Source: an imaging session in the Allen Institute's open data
# Starting to run and keeping on running do different things to visual cortex

Running is known to raise visual responses in mouse cortex. In this mouse, that one statement covered three separate things. When the animal set off after a long rest, the number of excitatory cells active on each picture more than doubled, and the surge faded over tens of seconds even as the mouse sped up. Steady running left a narrower gain, strongest in the deepest cells imaged and weakest at one of the middle depths. And the eye moved to a new position during running, which probably explains why a quarter of the most dependable cells fell almost silent.

The session suits these distinctions because the mouse had nothing to earn. Head-fixed on a wheel, it alternated of its own accord between long rests and fast running, at a median of 45 cm/s, while the same eight pictures kept appearing.

## The circuit and the experiment

Primary visual cortex (V1) is the main cortical target of the visual thalamus. The neighbouring lateromedial area (LM) is one of the next stages. In both, excitatory neurons carry the visual message onward, under the control of local inhibition and of arousal signals from outside the cortex.

The Allen Institute used a two-photon microscope to image 613 excitatory cells in V1 and 275 in LM together, in one 138-day-old male mouse expressing the calcium indicator GCaMP6f. Each area was sampled about 11 times a second at nominal depths of 75, 150, about 225 and 300 µm. An "event" below is a detected calcium rise, probably most often a burst of spikes, since many single spikes go unseen. A cell is "active" on a flash if it has an event within about half a second.

The mouse had been trained to lick when a repeating picture changed. On this day it watched without reward, and the pictures were a second set that it had met in four earlier sessions. For an hour, a picture appeared for 250 ms every 750 ms. It changed 354 times, and 185 flashes were omitted. Grey screen came before and after, and a short film closed the session. All measurements below come from this one session. Other studies are named where they are used.

## About twenty active cells are enough to name the picture

The median cell produced 1.6 events a minute. An average flash activated 2.4% of the population, about 22 cells, against 1.4% in the same span of grey screen. The busiest tenth of the cells produced 35% of the events and, because their events were larger, 60% of the summed signal.

Although 63% of cells had a statistically clear picture preference, most expressed it rarely. Only 193 cells (22%) answered their best picture on more than one flash in ten, and only 26 on more than half. I call these 193 the dependable cells. Three quarters of them gave no other picture even half their best response. Sparse as it was, the pattern across all 888 cells on a single flash identified the picture in 97% of held-out trials, where chance is 12.5%. The dependable cells alone did almost as well.

The likely basis is that most cells sit well below their threshold for bursting, so only a closely matching picture carries them over. That leaves a large reserve of weakly driven cells for a change of state to draw on.

## The end of a long rest briefly recruits the reserve

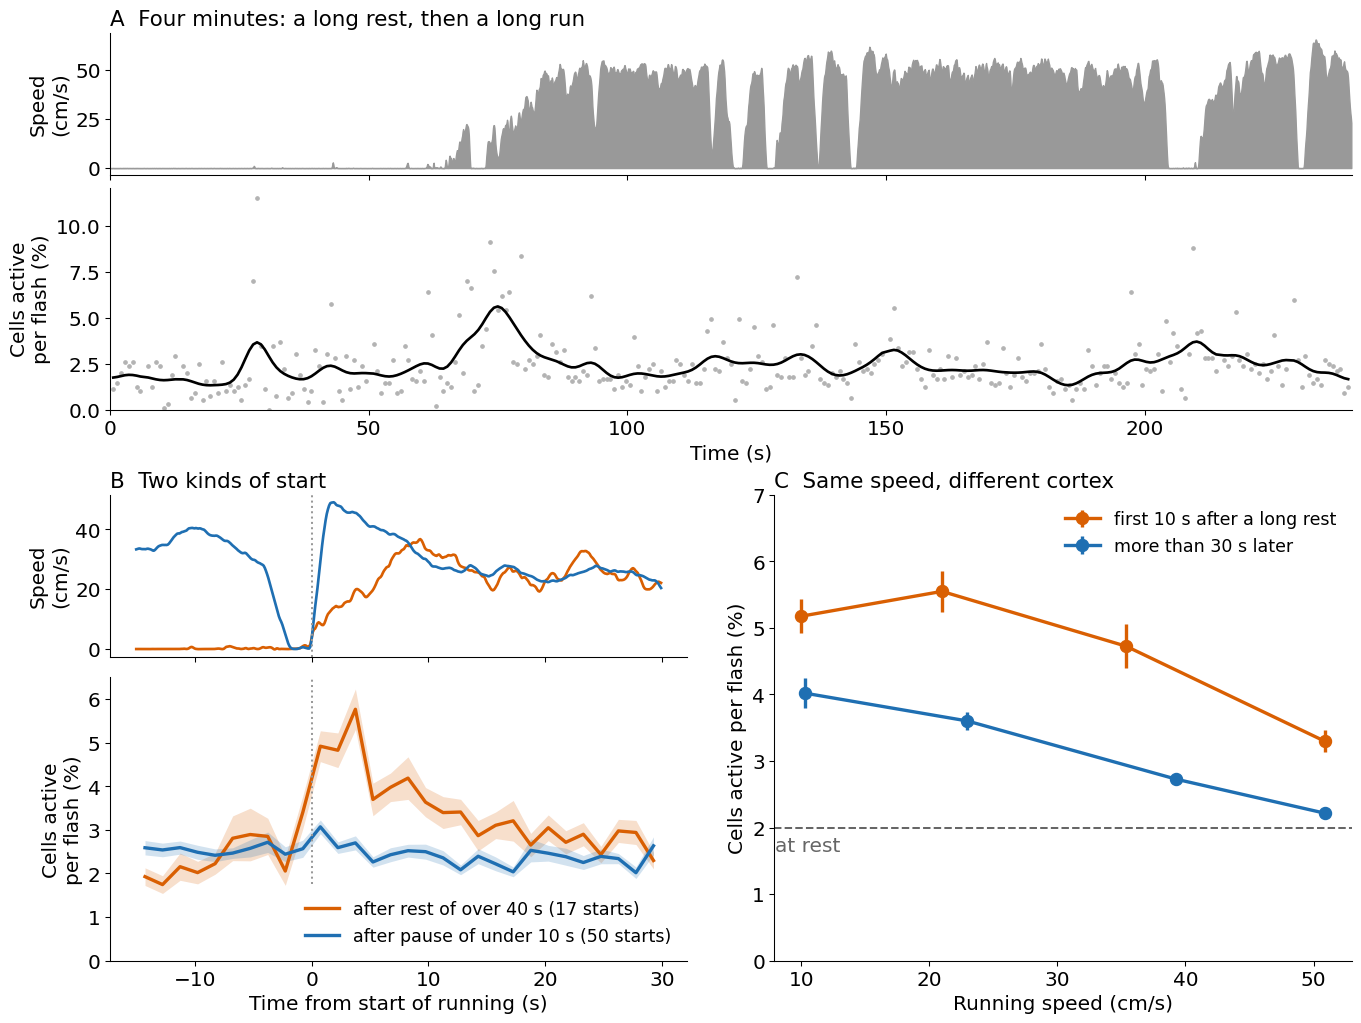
The mouse began running after more than 40 s of rest 17 times during the pictures. Every time, more cells became active. The average rose from 2.0% per flash earlier in the rest to 4.4% over the first ten seconds of the run (panels A and B). The surge then decayed with a time constant of about 11 s (95% interval 8 to 17 s). After half a minute, running held activity at only 2.6%. I call that later state steady running.

Starting to move was not enough. After 50 pauses of under ten seconds, the mouse accelerated much harder, yet activity averaged just 2.6% over the next ten seconds.

The surge drew mainly on the 695 cells outside the dependable group. Their chance of being active went from 1.2% at rest to 3.5% in the surge, then back to 1.4% in steady running. They kept their preferences while recruited, answering their usual best picture nearly twice as often as the others. Activity in the grey gaps between flashes also rose 2.6-fold, and two starts on a blank screen raised activity too. The cells seem to have become generally more excitable, with pictures still steering which ones fired.

Speed accounts for part of this, in an unexpected direction. Even well into a run, more cells were active in slow movement than in fast: 4.0% near 10 cm/s and 2.2% near 50 cm/s (panel C). Most of those slow moments came within about two seconds of a standstill, so stopping and restarting may matter more than speed itself. The mouse set off slowly after a rest, but the surge stood out at every speed. About two thirds of its excess over steady running remained after allowing for speed, acceleration, pupil size, gaze and brain movement. Activity did track brain movement, but the extra signals had the fast rise and slower fall of calcium transients. Large upward deflections in the recruited cells outnumbered downward ones about a hundred to one, which shifting focus is unlikely to produce.

A short version occurred without running. During 30 brief pupil dilations at rest, activity jumped from 1.8% to 4.0% for about two seconds. The brain also moved at such moments, so the mouse was probably fidgeting.

My guess is that the surge reflects noradrenaline. Noradrenergic axons in cortex accompany rapid dilations, and their activity decays after walking begins, whereas cholinergic axons stay active throughout (Reimer and colleagues, 2016). Noradrenaline also engages astrocytes that restrain arousal-driven firing (Reitman and colleagues, 2023), which could help end the surge. Neither signal was measured here.

The fading may not be general. During the film, a single spell of running nearly doubled activity and kept it there for two minutes, although that running was slower and often interrupted. And in somatosensory cortex, neurons have been reported to answer a second run as strongly as the first (Fedotova and colleagues, 2023).

## Steady running favours the deepest cells

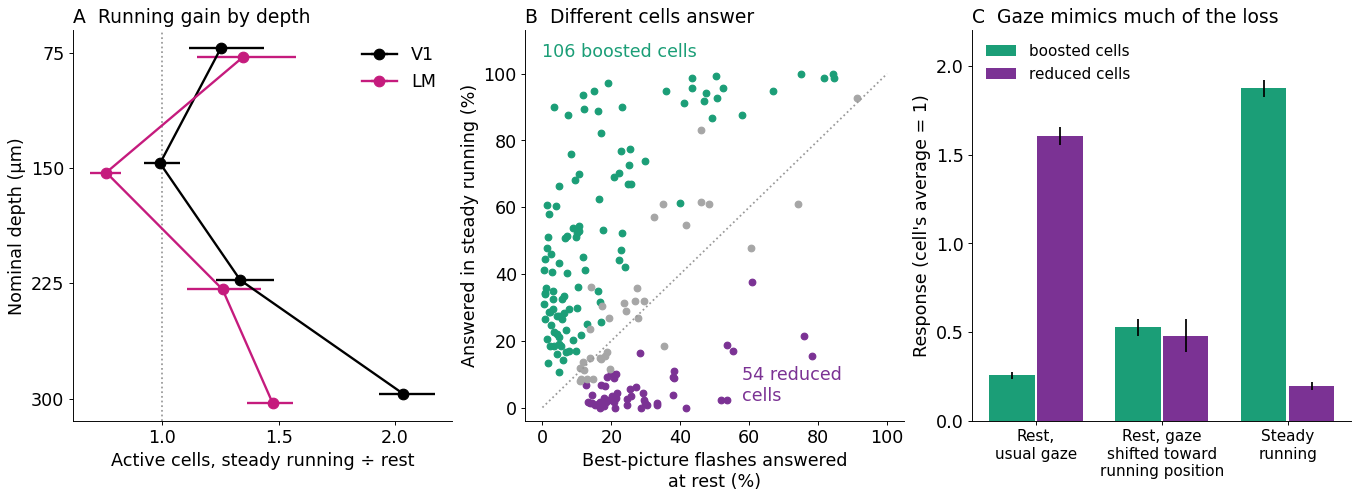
In V1 the surge was even across depth, raising activity 2.4- to 2.6-fold in all four planes; in LM it ranged from 1.5-fold at 150 µm to 2.4-fold at 300 µm. What remained afterwards was uneven in both areas (panel A). Steady running doubled the number of active V1 cells at 300 µm, raised it about 1.3-fold at 75 and 227 µm, and left it unchanged at 150 µm. LM had a similar profile, with a 1.5-fold rise at 300 µm and a fall to three quarters of the resting level at 150 µm.

Eye position contributed to the dip. At matched gaze the fall in LM disappeared, but the contrast in V1 survived, with a gain of about 1.2 at 150 µm against 1.9 at 300 µm. In V1 it also appeared on grey screen, where steady running halved activity at 150 µm and raised it by a quarter at 300 µm. It did not hold during the film, when running roughly doubled activity at every depth. So cells at 150 µm can be boosted, given a different stimulus or a different kind of running.

Acetylcholine is a plausible source of the lasting gain. Cholinergic axons in visual cortex signal whether the mouse is running, and stimulating them enhances responses in layer 5 but not in layer 2/3 (Yogesh and Keller, 2024). The match is only suggestive, since the layers of the cells imaged here are not established.

## Cells that running seems to silence may have lost their view

The modest average effect of steady running hid a large turnover (panel B above). Of the 193 dependable cells, 106 more than doubled their response and 54 lost more than half of it. The boosted cells went from answering 17% of their best-picture flashes at rest to 53% while running. The reduced cells went from 28% to 5%. Each cell's behaviour was highly repeatable, with a correlation of 0.95 between separate halves of the trials.

These look like two cell types, but the eye, which could be tracked about two thirds of the time, offers a simpler account of the second group. During running it sat to one side, displaced by about 30% of the resting pupil's width. Sometimes it moved toward that position while the mouse was at rest. The reduced cells then lost about 70% of their response with no running at all (panel C above). Across cells, sensitivity to gaze at rest predicted the effect of running on separate trials, with rank correlations of 0.4 to 0.5. Sensitivity to pupil size did not (0.05). And during the film, 45 of the 54 reduced cells were more active while the mouse ran, about the same share as in the whole population.

Probably a shift of the eye slides the picture across a cell's receptive field, the small patch of the scene that it sees, and removes the feature that drove it. Receptive fields were not mapped, and gaze could also be a marker of some unmeasured state. It explains much less of the boost: at the same eye position, boosted cells still responded about three times as strongly in running as at rest.

The message survived the turnover. Response patterns learned at rest identified the picture on 99% of running flashes. The reverse transfer reached only 73%, as expected if running adds informative cells that are quiet at rest.

## Separate cells mark a picture's arrival and its departure

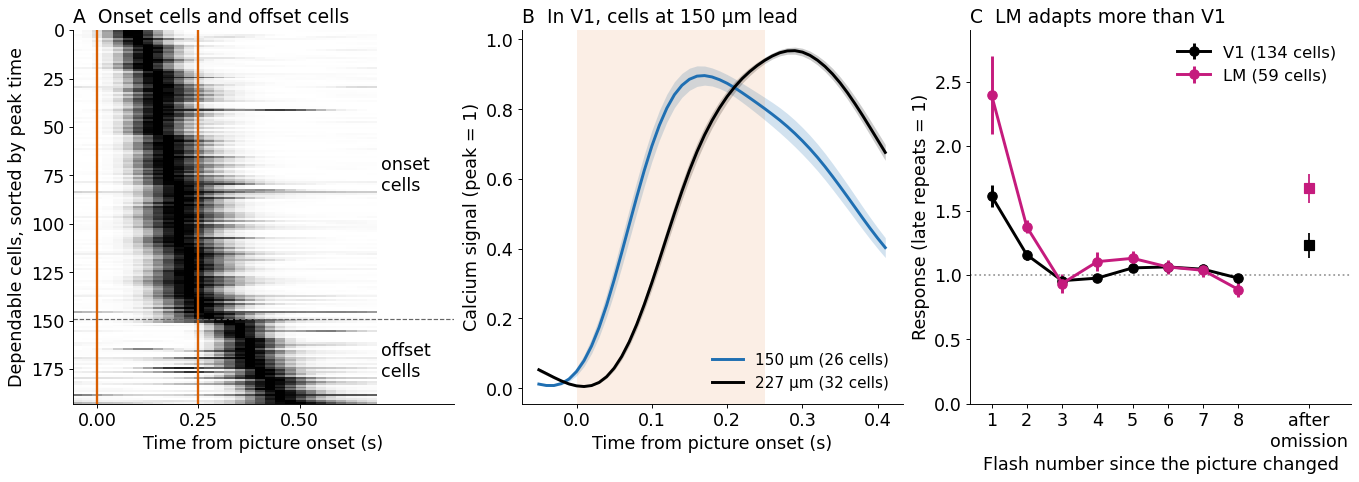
The dependable cells fell into two groups by timing (panel A; orange lines mark the start and end of the picture). The 149 onset cells peaked about 175 ms after their picture appeared. The other 44 peaked about 125 ms after it vanished. Of all 193, 99% kept their group in both halves of the trials. The offset cells were tied to particular pictures and were not simply keeping time: when their picture was omitted, their activity at the usual moment fell to 3% of normal.

They may respond to the local contrast reversal as a picture returns to grey, or rebound from picture-specific inhibition. Because every flash lasted equally long, a much delayed onset response cannot be excluded.

The cells at 150 µm stood out again. In V1, onset responses there reached half height at about 80 ms, against 130 ms in the simultaneously scanned plane at 227 µm (panel B); the other two depths fell in between. LM showed the same lead, though with only eight cells per plane. Offset cells were also commonest at 150 µm in V1, making up 15 of 41 dependable cells against 13 of 93 elsewhere. Early, brief responses would suit cells close to the thalamic input, which is surprising at so shallow a depth. These cells may receive unusually direct input, or the planes may lie deeper than their labels say. The V1 plane labelled 75 µm, which should fall in the sparsely populated layer 1, was already packed with cell bodies.

## LM discounts repetition more than V1 does

A changed picture activated 3.7% of cells, and a well-repeated one 2.3%. For the median dependable cell, the first flash evoked 1.6 times the late response in V1 and 2.4 times in LM (panel C above). The decline was complete by the third flash, 1.5 s later. LM's larger effect held in stillness and in running, in both halves of the hour, and for seven of the eight pictures. Not every cell adapted: 28% of dependable V1 cells showed no decline, against about one in ten in LM.

A pause alone restored part of the response. After one omission, the unchanged picture evoked 1.2 times the late response in V1 and 1.7 times in LM. Cells that gained most from a change also gained most from the pause, with rank correlations of 0.4 to 0.55.

The cells remembered little else. The identity of the preceding picture mattered in 18 of 193 cells, where about 10 would pass by chance. Whether a returning picture had been absent for eight seconds or five minutes made no clear difference.

This fits a fatigue of the particular inputs that each picture uses, recovering over seconds. Synaptic depression of that kind can support this task in network models (Hu and colleagues, 2021). LM may adapt more because it inherits V1's decline and adds its own.

## The mouse anticipates each flash, while most cells ignore a missing one

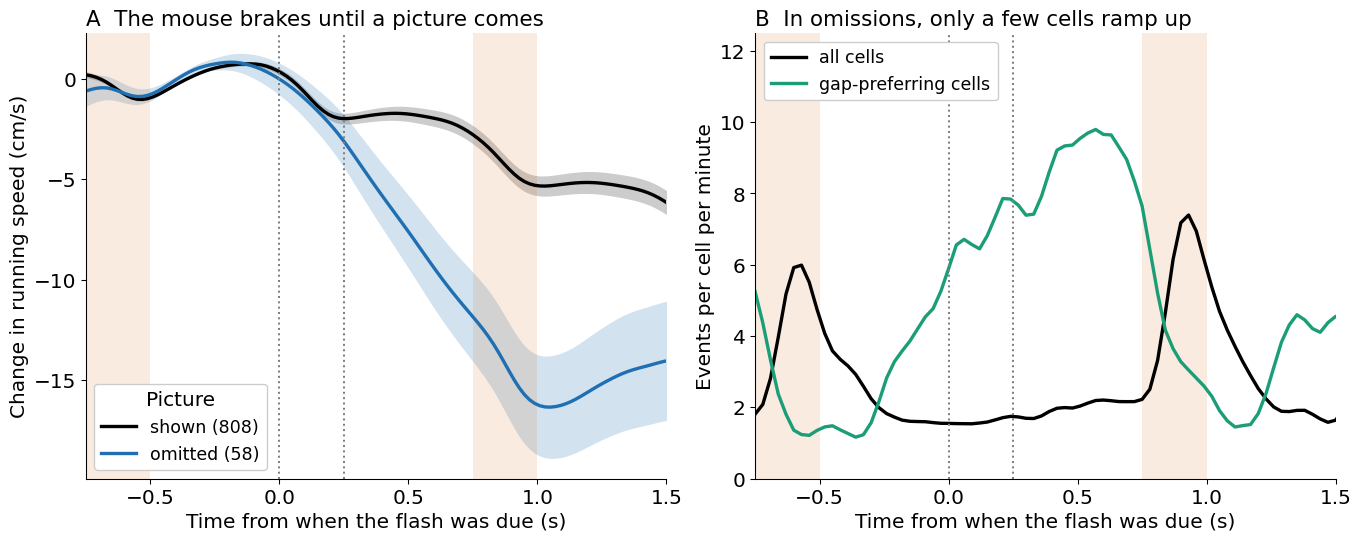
Even unrewarded, the mouse kept time with the screen. Its running slowed slightly as each flash came due and levelled off once the picture had appeared. When the picture failed to come, it kept braking until the next one (panel A; shading marks neighbouring flashes and dotted lines the one that was due). From a fast run, it lost 15 cm/s within about a second of an omission, against 5 cm/s after an ordinary repeat. It came almost to a stop after 31% of 58 omissions, against 12% of ordinary repeats. This looks like a habit carried over from training.

The excitatory population showed no matching burst. Its activity during omissions equalled its activity on prolonged grey screen. It also held little trace of the missing picture, which could be identified on only 17% of omissions, close to chance.

A minority of 63 cells, 12% of those in LM and 5% in V1, were more active in omissions than in ordinary flash cycles; about nine would be expected by chance. Only two were dependable picture cells. On held-out omissions, such gap-preferring cells reached three times their usual rate, including when the mouse was still. But their climb began before the flash was due and ended when the next picture arrived (panel B). They reached only 1.5 times their grey-screen rate, and each fired on about 8% of omissions.

The simplest reading is that pictures inhibit these cells and a long gap lets them recover and overshoot. A weak expectation signal remains possible. Other work with this task finds prominent omission signals in VIP interneurons (Najafi and colleagues, 2025), which were not recorded here.

## V1 and LM rise and fall together

Given the picture and its place in the sequence, the number of cells active on a flash had about eleven times the variance it would have if cells fired independently. Running explained little of this: the excess was just as large at rest, and sevenfold in steady running. The two areas shared these fluctuations, with a correlation of 0.6 between their counts of active cells, both at rest and in steady running. At rest the count also tracked small movements of the brain, with a correlation of 0.5, so fidgeting may lie behind part of it. The largest response of the hour, 156 cells, came on the very first flash.

Individual pairs were only weakly coupled, with a mean trial-to-trial correlation of 0.01. Dependable cells that preferred the same picture were more closely linked while it was showing: 0.09 within an area, whether or not they shared a depth, and 0.06 between V1 and LM. Steady running loosened the link across depths, from 0.10 at rest to 0.04.

These groups did not clearly persist without their picture. On grey screen, cells with the same preference were hardly more correlated than cells with different preferences (0.010 against 0.008, within chance). The likeliest explanation is a fluctuating drive shared by both areas, which shows up in whichever cells the current picture has brought near threshold. The surge after a long rest may be the slowest and most visible form of that drive.

